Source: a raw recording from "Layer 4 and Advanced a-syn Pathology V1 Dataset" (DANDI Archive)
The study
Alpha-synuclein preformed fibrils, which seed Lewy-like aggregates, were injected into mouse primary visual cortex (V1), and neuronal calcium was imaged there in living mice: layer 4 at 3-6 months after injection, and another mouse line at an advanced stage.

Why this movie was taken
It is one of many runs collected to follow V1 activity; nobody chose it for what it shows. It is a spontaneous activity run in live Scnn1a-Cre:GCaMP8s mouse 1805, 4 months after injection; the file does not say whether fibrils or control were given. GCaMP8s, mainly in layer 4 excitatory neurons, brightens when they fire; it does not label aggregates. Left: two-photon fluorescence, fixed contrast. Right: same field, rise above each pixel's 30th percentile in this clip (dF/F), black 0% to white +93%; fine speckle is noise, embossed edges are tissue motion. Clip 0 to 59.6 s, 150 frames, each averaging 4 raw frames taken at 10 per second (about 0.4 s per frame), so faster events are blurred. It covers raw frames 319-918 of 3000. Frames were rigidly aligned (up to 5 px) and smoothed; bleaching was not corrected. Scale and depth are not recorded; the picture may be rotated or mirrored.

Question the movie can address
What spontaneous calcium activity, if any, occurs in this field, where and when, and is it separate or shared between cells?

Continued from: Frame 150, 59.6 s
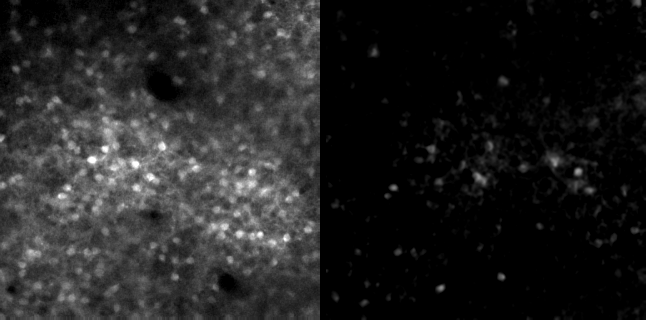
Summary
Layer 4 excitatory neurons normally relay thalamic input and excite one another. GCaMP8s reports their firing as somatic calcium that rises with spikes and falls as it is cleared. Here, strong bouts passed mostly from cell to cell. Four stacked central-band neurons brightened together at 5.2 s. A round and an elongated neuron fired strongly from 14.4 s; the elongated one declined from 16.0 s, the round one only after about 17.6 s. Central-band neurons followed at 17.2-22.4 s, some with probable dendrites lit, while neuropil rose across the field to a peak at 21.6 s. Activity then moved to the bright-row side by 23.6 s. From 31.6 to 32.4 s the same central-band stack was recruited again, with neuropil up about 30% around it and at least 10% elsewhere; haze and somata then fell together, at cell-specific rates. Activity moved to the bright-row side (37.6 s), the opposite side (48.0 s) and back again. A compact group was active at 58.4 s and partly returned at 59.6 s. The imaged plane shifted slightly after about 43 s and focus was worst at 55.6 s, so the last third is less certain.

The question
The movie answers this partly. Spontaneous firing clearly occurs, lasts from under a second to several seconds, and is scattered across the field with changing local concentrations. Strong firing is mostly separate: at 16.8 and 23.6 s a few neurons are strongly active while most are near baseline. It is sometimes shared locally, at 5.2, 31.6-32.4 and 58.4 s. A weaker shared component is field-wide: near 21.6 and 32.4 s neuropil rose 10-32% everywhere, and roughly a quarter of about 300 candidate somata were active, against under a tenth on average over the first 42 s; more onsets coincided than chance timing gives. Imperfect removal of neuropil light could inflate those counts. Over that period pairs of cells correlated only weakly (about 0.1 nearby, 0.07 far apart). Frames of 0.4 s cannot order spikes or separate common input from mutual excitation. Because each baseline comes from this clip, steady firing would be missed. Without treatment information, nothing here can be attributed to alpha-synuclein.

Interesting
1. The same neurons fire repeatedly, some together. The central-band stack co-fired at 5.2 and 31.6-32.4 s, yet its oval member also burst without its upper neighbour at 17.2 and 20.4 s. The pointed neuron was strong from 23.2, 28.8 and 37.2 s, and the far-edge neuron from 1.6, 16.8, 23.6 and 29.2 s. This could mean an excitable or strongly driven subset with flexible partners. Confidence is moderate for repetition, low for a fixed ensemble, and lower for the edge cell because shifts affect it. Test: event rates and co-firing per cell across all 3000 frames and other sessions.

2. Probable dendrites light during strong bouts, and their signal disappears before the soma's (15.2-16.0, 17.2 and 21.2-22.4 s). Back-propagating spikes with faster dendritic clearance could explain this. Confidence is low to moderate, given weak signals and motion. Test: faster, higher-magnification imaging of sparsely labelled cells with a structural marker.

3. Neuropil rises in every part of the field near 21.6 and 32.4 s while somata stay sharp and bright, unlike the true defocus at 55.6 s. Two other spontaneous runs with less tissue shift, one from this mouse, show rises of similar size, so they are probably common in these recordings. In layer 2/3 of V1, neuropil is also coherent over at least 200 µm (PMC5519560). A broad input, perhaps linked to arousal, could drive them. Confidence is moderate that they are neural, low for the source. Test: an activity-independent second label, thalamic axon imaging, and tracking of running and pupil size.

